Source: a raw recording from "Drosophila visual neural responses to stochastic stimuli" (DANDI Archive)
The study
The authors altered ion channel expression in single cell types of the fly motion-detection circuit and asked how the timing of excitatory and inhibitory inputs affects the speed tuning of the direction-selective T4 (light edges) and T5 (dark edges) neurons. T4 receives excitation from Mi1 and Tm3 and inhibition from Mi4 and CT1.

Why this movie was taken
It is one of many recordings, from manipulated and control flies. This female, labelled T4T5_GC6f_Mi1, appears to be a genetic control: Mi1 driver, no manipulation. The optic lobe of the living fly is imaged by two-photon microscopy (930 nm); T4 and T5 carry GCaMP6f, brighter as calcium rises. Left: fluorescence, fixed contrast. Right: dF/F against each pixel's 25th percentile in this clip, black -32.5% to white +352.4%, dim pixels damped. The clip covers 0 to 59.69 s, 195 frames, each averaging 4 raw frames (about 0.31 s), assuming 13 Hz (the series header says 3 Hz, taken as an error). It is only the start of the recording (raw frames 1-780 of 11199). Visual stimuli were used, but their content and times here are not stored. Horizontal stripes or uniform flicker are probably stray light. Prior motion correction can leave black margins and jumps; 5 raw frames were moved back. Bleaching is uncorrected. Scale not recorded; orientation may be rotated or mirrored.

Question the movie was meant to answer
Does calcium in T4 and T5 neurons of a control fly change during the visual session, and if so where and when?

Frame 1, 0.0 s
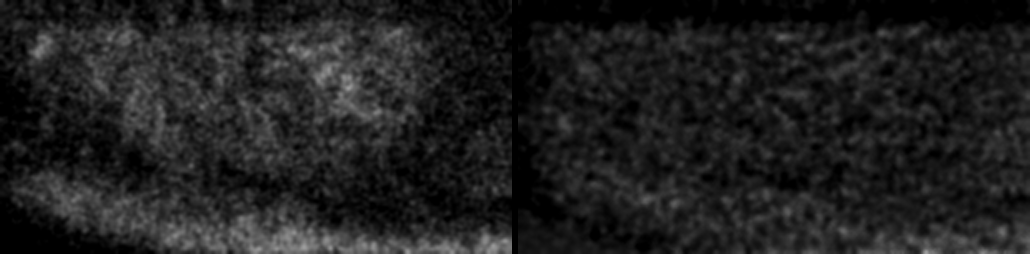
T4 and T5 are the first strongly direction-selective neurons in the fly's motion pathway. From other work, T4 dendrites lie in medulla layer 10 and T5 dendrites in lobula layer 1, and both send axons to the lobula plate, where four layers each represent one direction of motion. T4 compares excitation from Mi1 and Tm3 with offset, differently timed inhibition from Mi4 and CT1, so a moving light edge drives it best in one direction. Depolarization opens voltage-gated calcium channels, and GCaMP6f reports the calcium that enters. This fly probably carries the Mi1 driver without a channel manipulation, so it should show how the circuit responds with its normal input timing.

Here the labelled neurites fill a broad region, separated by a dim gap from a curved band that is probably a dendritic layer. Much of that region holds faint oblique strands, probably bundles of axons and cell-body fibres like those T4 sends through the second optic chiasm (PMC6797552), while the brighter, granular patch beside them is more likely neuropil, perhaps lobula plate terminals. Its brightness could reflect denser neurites, more indicator or higher resting calcium. The neurons appear near their resting level: dF/F is low and finely mottled, mostly photon noise, with only a slight elevation along part of the band. No column or layer stands out as active, and one frame cannot show whether a stimulus is on.

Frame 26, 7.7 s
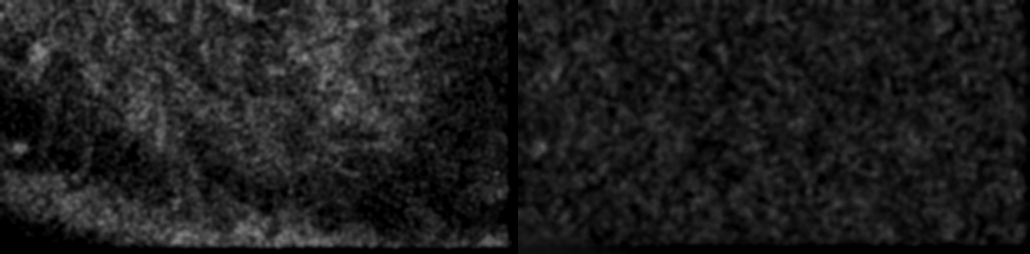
T4 and T5 stay near their resting calcium level through these 8 s. dF/F remains a fine mottle that reshuffles from frame to frame, and no column-sized patch or layer rises and holds together. GCaMP6f rises and decays within a few hundred milliseconds to about a second, so a sustained response across many terminals should have shown. Weak or brief single-cell signals could still be lost in the noise. In other work, T4 and T5 respond little to static or uniform scenes, so the quiet probably means no effective motion was being shown, though the stimulus record cannot confirm this.

The slight elevation along the band at the start is mostly gone within a few seconds. Because the tissue also shifted then, I now read it as more likely displacement, perhaps with some bleaching, than calcium. One small spot in the gap, perhaps a neurite in cross-section, is slightly brighter at the end, but movement through focus could explain it.

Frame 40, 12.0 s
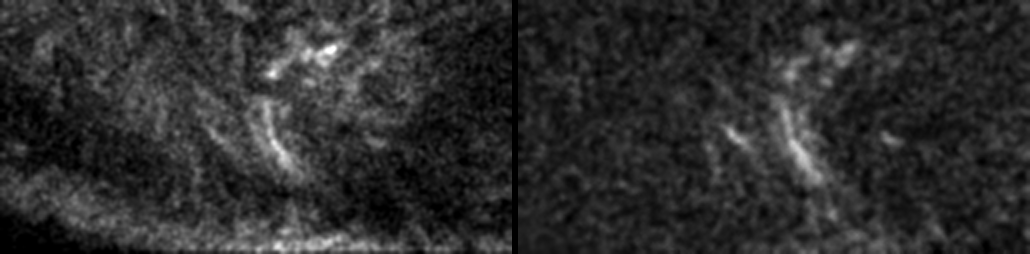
T4/T5 neurites have just taken up calcium, the first clear response in this clip. The rise starts at 11.7 s in one thin oblique strand and a short streak beside the brighter resting patch, perhaps preceded from about 11.1 s by a faint spot in the dim region beyond that patch. By 12.0 s a long, slightly curved strand and a cluster of spots along the patch's border have joined them, while the first strand has shortened; the strongest have at least doubled their GCaMP6f fluorescence. Most surrounding neurites stay dim, and the brightening is too strong and too selective for the small tissue shift to explain well.

The strands are probably bundled axons, and the spots terminal swellings, where depolarization opens voltage-gated calcium channels. Faint traces continue across the gap, and the stretch of the band they reach is also starting to rise, so some active neurites may link the two. Because T4/T5 axons keep the map of visual space, such a restricted response fits motion crossing a small part of the visual field, or favouring one direction-tuned layer. Spontaneous activity remains possible, and T4 cannot be told from T5 here.

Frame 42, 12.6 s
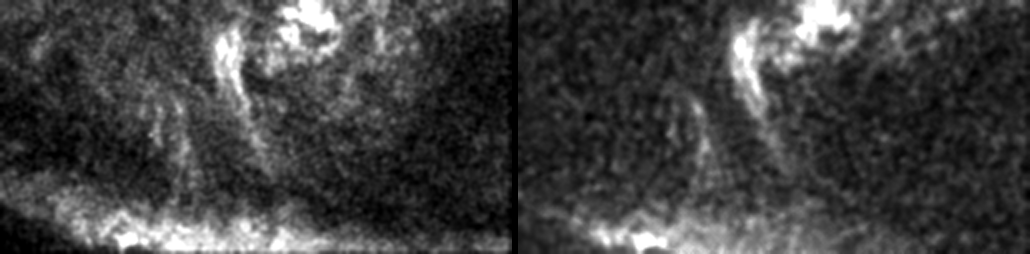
T4 and T5 now respond much more strongly, and the activity moves on to neighbouring neurites, as expected if motion is sweeping across the fly's visual field. At 12.3 s the cluster of probable terminals jumps to the top of the dF/F scale, at least about 4.5 times its baseline. By 12.6 s its part nearest the long strand has fallen back, while a bundle beside the earlier strand is bright, and the thinner strand has been replaced in the same direction. A faint patch elsewhere in the neuropil barely shifts, so tissue movement cannot explain most of this.

The probable dendritic band, whose first stretch was already rising with the terminals at 12.0 s, brightens broadly by 12.3 s, then peaks toward the same side. At 0.3 s per frame the two rise together, as expected if dendritic excitation and terminal calcium belong to the same columns; conduction between them is too fast to see. Successive columns are probably receiving excitation, with calcium clearing behind them. This ordered spread makes spontaneous activity less likely, though the stimulus remains unconfirmed.

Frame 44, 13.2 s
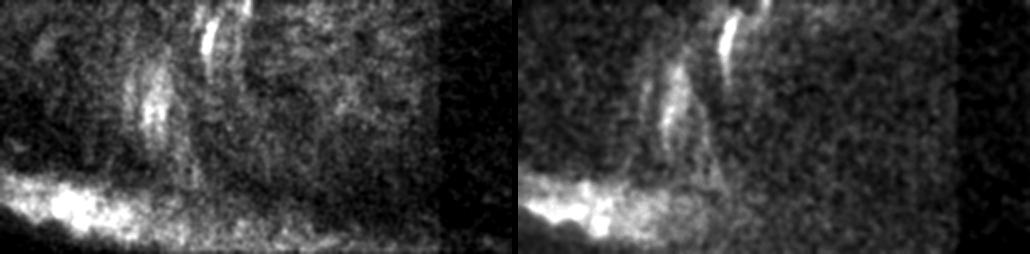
The wave of T4/T5 activity keeps travelling in the same direction, with new neurites taking up calcium while those behind return toward rest. The cluster of probable terminals, saturated at 12.6 s, more than halves by 12.9 s, when only its outer part is still bright, and by 13.2 s is down to about a fifth, so its excitation has probably ended and calcium is being cleared. The long bundle gives way to a short pair of strands and then one narrow strand. Nearer the band, two converging strands light up, and activity then concentrates in a patch on their leading side.

The probable dendritic band shows the same order more clearly: its strong response spreads toward the leading side while the stretch behind fades. Terminals and dendrites advancing together is what retinotopic columns excited in turn by a moving edge should produce. The frame was re-registered here, so its blank margin is missing data, but a faint resting patch and the band's edge nearly hold position, arguing against tissue drift. The two strand groups could be different lobula plate layers, or bundles of axons at different depths.

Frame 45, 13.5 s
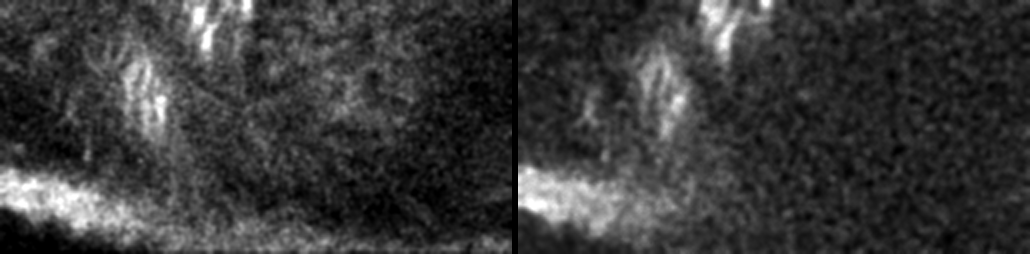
The T4/T5 response keeps moving toward the same side, but it is now spread over more neurites and is weaker at its peak in the probable dendritic band. There the saturated hot spots of 13.2 s have subsided to a more even, still strong signal, with the brightest remaining stretch at the leading end. Calcium is probably already being cleared from the columns excited first, while those ahead are still receiving input.

Among the probable axons and terminals, the single narrow strand far from the band gains a bright neighbour on its leading side, and the patch nearer the band resolves into several parallel strands. Further ahead, a small forked neurite and a spot close to the band rise modestly above rest, probably the next cells being recruited, though one frame cannot establish that. The blank margin has gone, so the frame was realigned; slight refocusing may sharpen the strands, but the faint resting patch nearly holds its place, so drift alone is unlikely to explain the advance.

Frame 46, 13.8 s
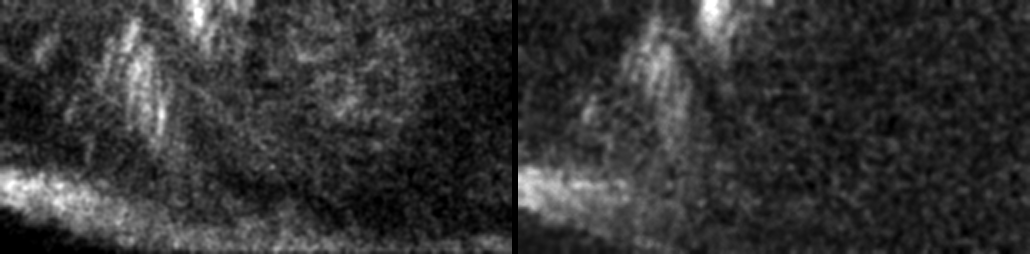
T4 and T5 are now recovering over much of the active region, while calcium stays high toward the leading side, as expected once a moving edge has passed most of these columns. In the probable dendritic band, the trailing stretch drops sharply within 0.3 s, leaving the strongest signal at the leading end, where the band leaves the field. A thin strip along its gap-facing border also outlasts the rest, perhaps a slower-clearing sublayer, though a slight focal shift could contribute.

Among the probable axons and terminals far from the band, the trailing strand fades while its leading neighbour stays near the top of the dF/F scale. The group nearer the band dims but now includes fainter strands on its leading side. Excitation has probably ended in the dimming neurites, where pumps are clearing calcium. The forked neurite ahead of them changes shape slightly but holds its level, about half above rest, while the neurites behind it fall. That fits its cells being among the last recruited, although their response is weak.

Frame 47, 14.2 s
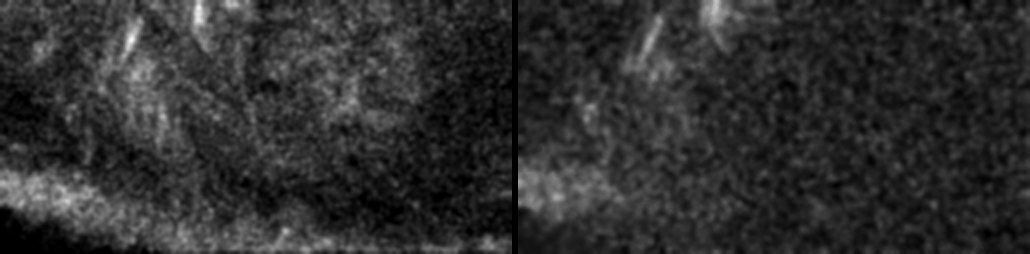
T4 and T5 are now returning toward rest across nearly the whole active region, including the leading side that was still strongly active at 13.8 s. In the probable dendritic band, the leading end nearly halves within 0.3 s, from about 130% to about 75% above rest, and turns patchy. Excitation has therefore probably weakened or ended there too, leaving calcium to be cleared. A moving edge could have passed beyond the columns in view, or the motion could have stopped; the missing stimulus times leave both possible. The thin strip along the band's gap-facing border no longer stands out, which weakens my suggestion of a slower-clearing sublayer.

Among the probable axons and terminals, the strand far from the band dims but stays clearly active. The broad parallel group nearer the band fades into a faint haze, while one narrow strand on its leading side remains bright, and the weak forked neurite further ahead has barely fallen. A few cells are therefore probably still driven or were excited later, in keeping with the order of the wave. Some refocusing may sharpen the strand.

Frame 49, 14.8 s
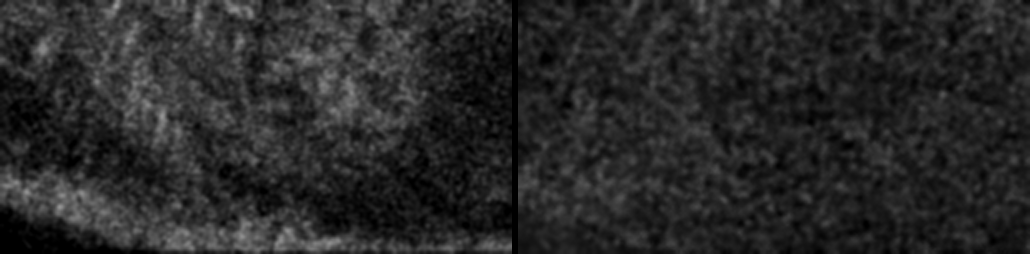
T4 and T5 have now returned close to their resting calcium level, ending a response that lasted about 2.5 to 3 s from first strand to last. In the probable dendritic band, the leading end drops to a weak signal by 14.5 s and only a faint haze remains at 14.8 s. The strand near the band fades first, while the strand far from it stays clearly bright at 14.5 s, then nearly vanishes. Its cells were probably excited more strongly or later. Resting patches remain visible in place, so loss of focus does not explain the recovery.

With excitation probably over, the calcium channels close and pumps and exchangers clear the calcium, while GCaMP6f's own unbinding helps set the fading rate seen here. A thin line along the band's gap-facing border at 14.5 s coincides with a small tissue shift, so it does not revive the slower-clearing sublayer idea. No new neurites are recruited in view, consistent with the motion leaving the imaged columns or stopping.

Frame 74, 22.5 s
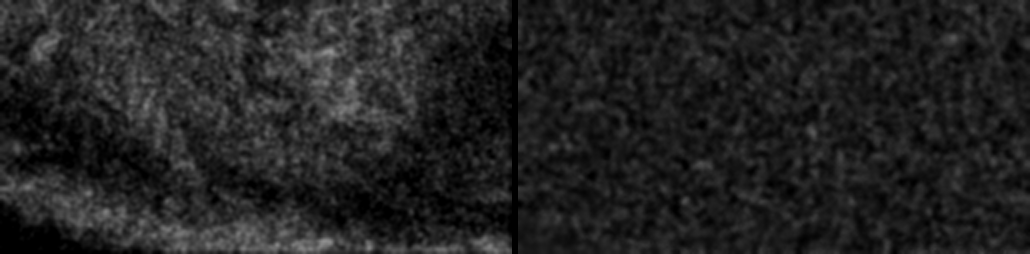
T4 and T5 have finished recovering and stay at rest for the remainder of these 8 s. The faint haze left over the probable dendritic band and the neurites nearest it at 14.8 s is gone by about 16 s, so it was probably the tail of the response, as the last calcium was cleared and unbound from GCaMP6f. After that, dF/F is only a shifting fine mottle, like that before 12 s, and no strand or patch rises and persists. The resting patches and the band remain recognisable, so the neurites have not left the focal plane.

The strongly driven cells show no lingering calcium elevation and no clear drop below baseline. Another sweep lasting 2 to 3 s should have been visible, though a brief or weak single-cell signal could be missed. The long silence fits a pause between stimuli, or motion that these cells do not prefer or that falls outside their part of the visual field.

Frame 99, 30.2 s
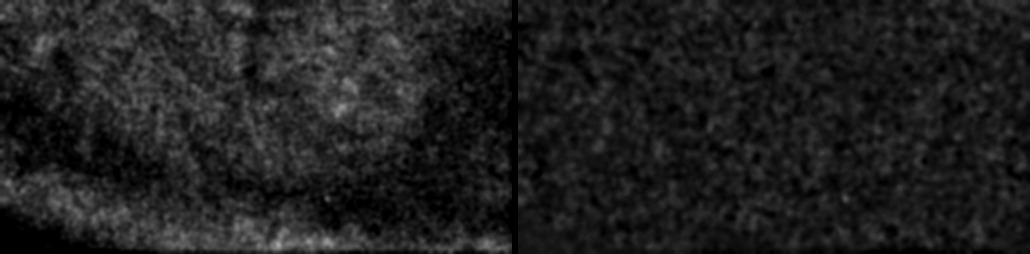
A small group of T4/T5 neurites takes up calcium and then recovers, a much weaker and more local event than the sweep at 12-15 s. A compact cluster in the brighter resting patch is modestly raised at 24.9 s, peaks at about 25.5-25.8 s at roughly 45% above rest across the cluster, and breaks into weaker spots as it declines. It is back near rest by 27.4 s and stays there through 30.2 s, so excitation has ended and calcium has been cleared.

The spots are probably terminal swellings of a few neighbouring columns. The earlier strands and nearly all of the probable dendritic band stay at rest; only the band's end nearest the patch, at the edge of the field, is slightly raised from 25.2 to 26.5 s. These are different neurites from those the sweep used, since this part of the patch hardly responded then. Two other control flies also respond at about 23-26 s, which favours a shared visual stimulus over spontaneous activity. A focal shift could add to the rise, but surrounding neurites hardly change. A differently tuned layer, or T5 rather than T4, could explain why most of the band is silent.

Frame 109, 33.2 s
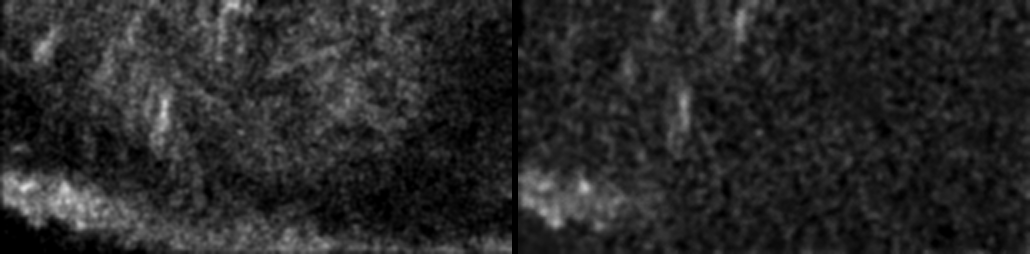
A second T4/T5 response is beginning, about 20 s after the first. The cells stay at rest until 32.3 s, then calcium rises at 32.6 s in one short strand, probably an axon or terminal bundle far from the probable dendritic band. By 33.2 s that strand is still active, a second strand nearer the band has joined it, with fainter ones nearby, and one end of the band has roughly doubled its GCaMP6f fluorescence or more. The rest of the band and the patch active near 26 s do not respond.

Excitation has probably reached a limited set of columns, opening calcium channels in their dendrites and terminals. As at 12 s, a strand leads the band, but these may be different cells. A slight refocusing sharpens some resting neurites, yet cannot readily explain so strong and local a rise in the band. Recruitment of separate neurites within 0.6 s suggests renewed motion, though no travel direction is established yet.

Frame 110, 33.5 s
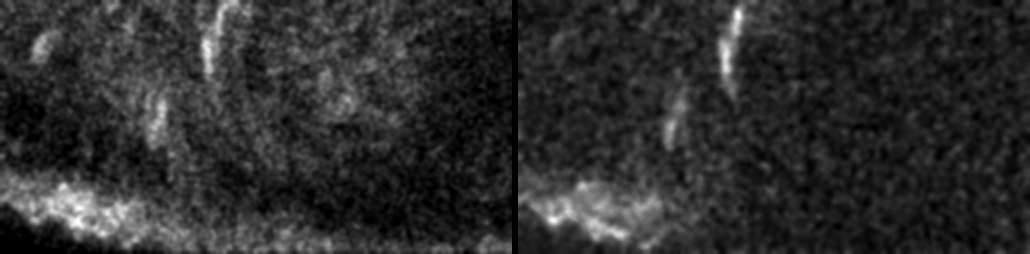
T4/T5 excitation is growing and reaching more columns. In the probable dendritic band, the calcium rise has spread from the end active at 33.2 s into the neighbouring stretch, about half as far again, and is stronger and more continuous. The strand far from the band rises most: it now fills a long, bright, slightly bent line near the top of the dF/F scale, so calcium is high along much of these probable axons or terminals. The strand nearer the band holds about the same level, with its brightest part slightly displaced.

Resting spots shift slightly the same way, so that displacement and the bright outer rim of the band are partly tissue movement. The shift is too small to explain the band's spread or the long strand. Channel opening in newly depolarized dendrites probably drives the rise. Spread along the band gives a first hint of travel, consistent with motion crossing adjacent columns, but the strands do not yet show a matching order.

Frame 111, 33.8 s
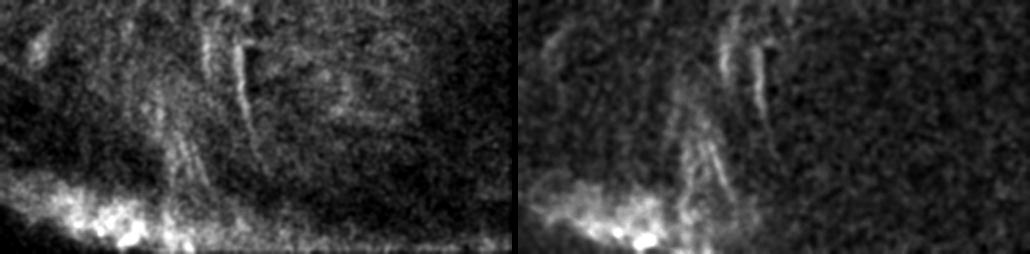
The second T4/T5 response is now clearly a travelling wave, and it runs the opposite way to the first: all three active groups move toward the brighter resting patch within 0.3 s. In the probable dendritic band, calcium rises sharply at the advancing end, where spots reach the top of the dF/F scale, while the stretch activated first weakens. Far from the band, the long bright strand dims and a thin curved neurite lights up on its leading side. Nearer the band, the earlier strand fades as several converging neurites brighten beside it.

These neurites extend through the gap, and at least one reaches close to the newly active part of the band. They are probably axons linking dendrites and terminals of the same or neighbouring columns, though continuity is not proven. A moving edge exciting successive columns, in the reverse order to 12-15 s, fits best, with calcium clearing behind it. Resting patches nearly hold position, so tissue shift cannot explain the replacement of whole strands.

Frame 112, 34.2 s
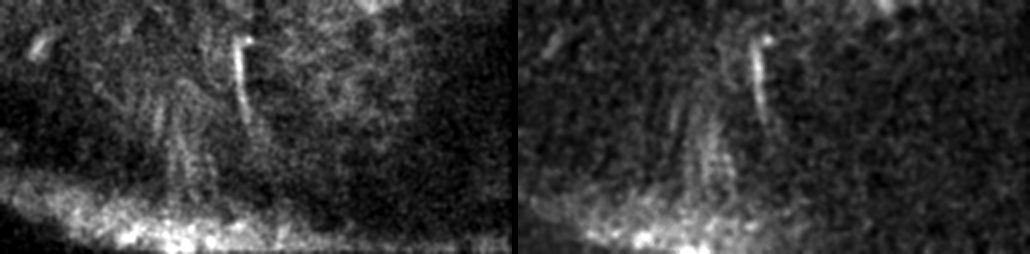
The T4/T5 wave moves on toward the brighter resting patch, and the columns it reached first are now recovering. In the probable dendritic band, calcium peaks further along the direction of travel, with a moderate rise spreading ahead of it. The stretch behind falls to a much weaker, grainy signal in 0.3 s. Excitation has probably ended there, while newly depolarized dendrites ahead are still opening calcium channels.

Far from the band, the trailing strand of the earlier pair is nearly gone, while the leading curved neurite becomes brighter, mainly in its upper part, with a spot beside its end that could be a terminal swelling. The converging neurites nearer the band blur into a broader, weaker group that still extends through the gap to the active band.

Spots at the border of the brighter patch begin to rise as well. They lie among the terminals that responded at 12.3-12.9 s, and the tissue has moved very little, so they are more likely the next terminals being excited than neurites shifting into view.

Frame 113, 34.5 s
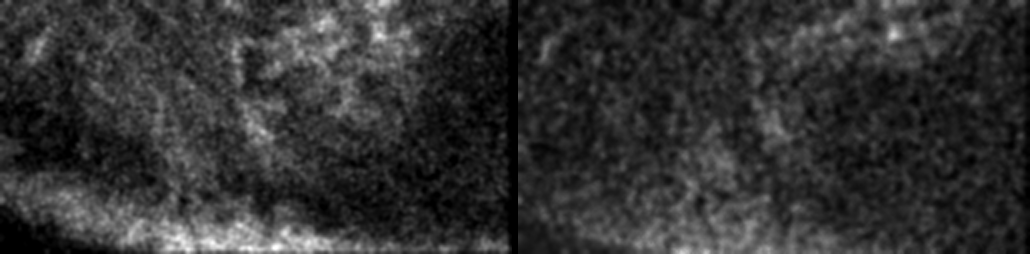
The T4/T5 wave weakens but keeps travelling, and now reaches the brighter resting patch. In the probable dendritic band, the first-excited stretches lose about half their signal in 0.3 s while the stretches ahead roughly double, so excitation is still arriving at new columns even though the peak is lower. The bright curved neurite far from the band falls to about a third, leaving a faint patch near its lower end, and the converging neurites in the gap dim to a haze. That fall is only slightly faster than those of the long strand and the terminals in the first wave, so clearance of calcium and its unbinding from GCaMP6f can largely account for it.

Along the border of the patch, many spots rise together to about 50% above rest. They resemble the cluster of probable terminals that led the first wave, now excited late because the motion probably runs the other way. Their response is several times weaker than before, which would fit terminals in a lobula plate layer that prefers the first direction. A little refocusing cannot be excluded, but neurites elsewhere hold their texture and position.

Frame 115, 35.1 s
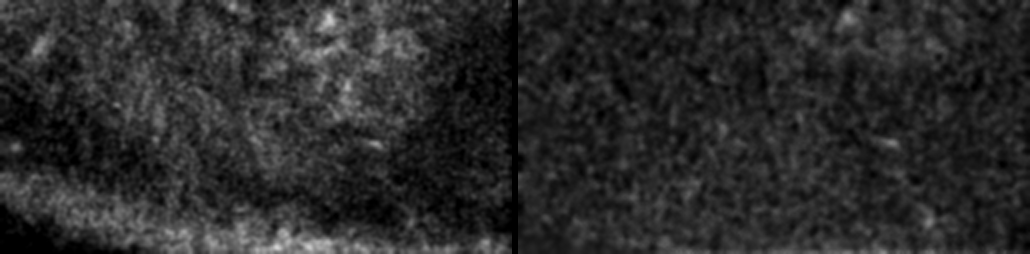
T4 and T5 are back near rest across nearly all the columns the wave crossed, ending a second response that lasted about 2.5 s, slightly shorter than the first. In the probable dendritic band, the remaining dF/F signal moves further toward the end nearest the patch at 34.8 s and is weak by 35.1 s, as is the haze in the gap. Excitation has probably ended there, leaving pumps to clear the last calcium.

The final signals lie toward the leading side. A thin neurite running toward the band is weakly raised at 34.8 s, then fades as a short streak and a spot nearer the band appear further ahead. The streak lies exactly where one was active at 11.7-12.0 s, so the neurite that was among the first excited in the first wave is among the last in the second. That makes refocusing an unlikely cause, and supports the same columns being crossed in reverse.

The spots along the border of the patch fade over the same 0.6 s, as expected of terminals at the end of their excitation, with one outlasting the rest.

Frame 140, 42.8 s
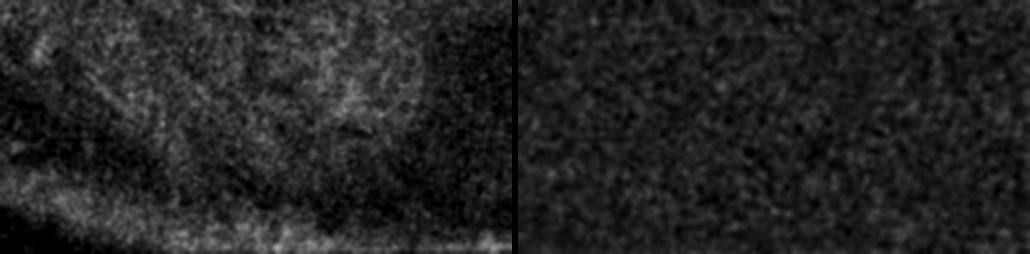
T4 and T5 complete their recovery from the second sweep and rest for most of these 8 s, apart from one weak, local calcium rise. The streak and spot near the probable dendritic band, and the spot left at the border of the brighter patch, are gone by 36.3 s, so no excitation continues in the columns in view.

From about 36.9 s a small group of neurites far from the band, across the broad region from that patch, begins to rise. It peaks at about 37.8-38.2 s at roughly 50% above rest, has fallen by half near 39 s and is back at rest by 40.0 s. This slow rise and fall resembles the one near 26 s, but in different neurites, which also lit up late in the first sweep and early in the second: probably axons or terminals of a few columns, depolarized again. The band does not respond and nothing travels, so weak or small-field motion, spontaneous activity, or a focal shift, since nearby texture also changes, all remain possible.

The quiet that follows again fits a pause between effective stimuli.

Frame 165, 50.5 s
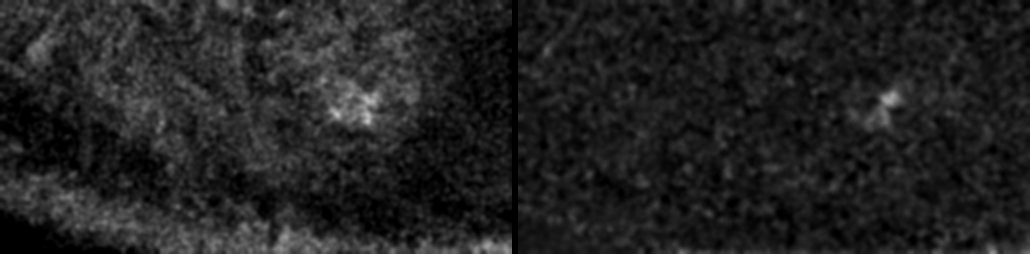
T4 and T5 rest until about 47.1 s, then a small group of neurites in the brighter resting patch takes up calcium. The rise starts at 47.4 s, is broad and modest across the patch at 48.0 s, and from 48.3 s concentrates in one strong spot with a weaker tail. The spot peaks near 49.2 s at about 2.7 times its resting signal, and at 50.5 s it has dimmed only slightly. It is probably a terminal swelling, with the tail either its neurite or neighbouring terminals. A signal held for over 2 s suggests prolonged or repeated excitation, since GCaMP6f would largely decay after one brief input.

The end of the probable dendritic band nearest the patch rises with it, peaks at 48.3 s, and has weakened by 50.5 s, while the rest of the band stays at rest. Nothing travels between columns, so this is not another sweep.

The tissue shifted around 46.5-47.1 s, so refocusing may contribute to the early haze and to the band's edge. It explains less well one spot strengthening as its surroundings fade. The same patch and band end rose together near 26 s, and two other control flies also respond at about 45-48 s, so a visual response is more likely than spontaneous activity.

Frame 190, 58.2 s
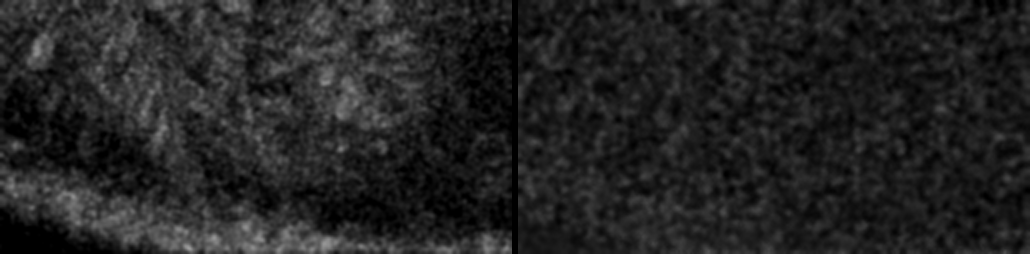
T4 and T5 clear the last calcium from the local response in the brighter resting patch, then stay at rest. The probable terminal swelling and its tail dim together in place, are weak by 51.7 s and gone by 52.9 s. The patch keeps much the same texture during the first part of this fade, so falling calcium explains it better than refocusing, which strengthens the case for a real response. Having lasted 3 s or more, the signal outlived what GCaMP6f decay alone would give, so excitation probably tapered off or repeated before stopping.

The faint rise at the near end of the probable dendritic band becomes a thin rim at the edge of the field and is lost by about 54 s; tissue movement could explain that.

No third sweep appears about 20 s after the second, although one lasting 2.5 s should have been caught. Effective motion for these columns therefore probably does not recur on a fixed 20 s cycle. Later fine changes in resting texture suggest slight refocusing, without a calcium rise.

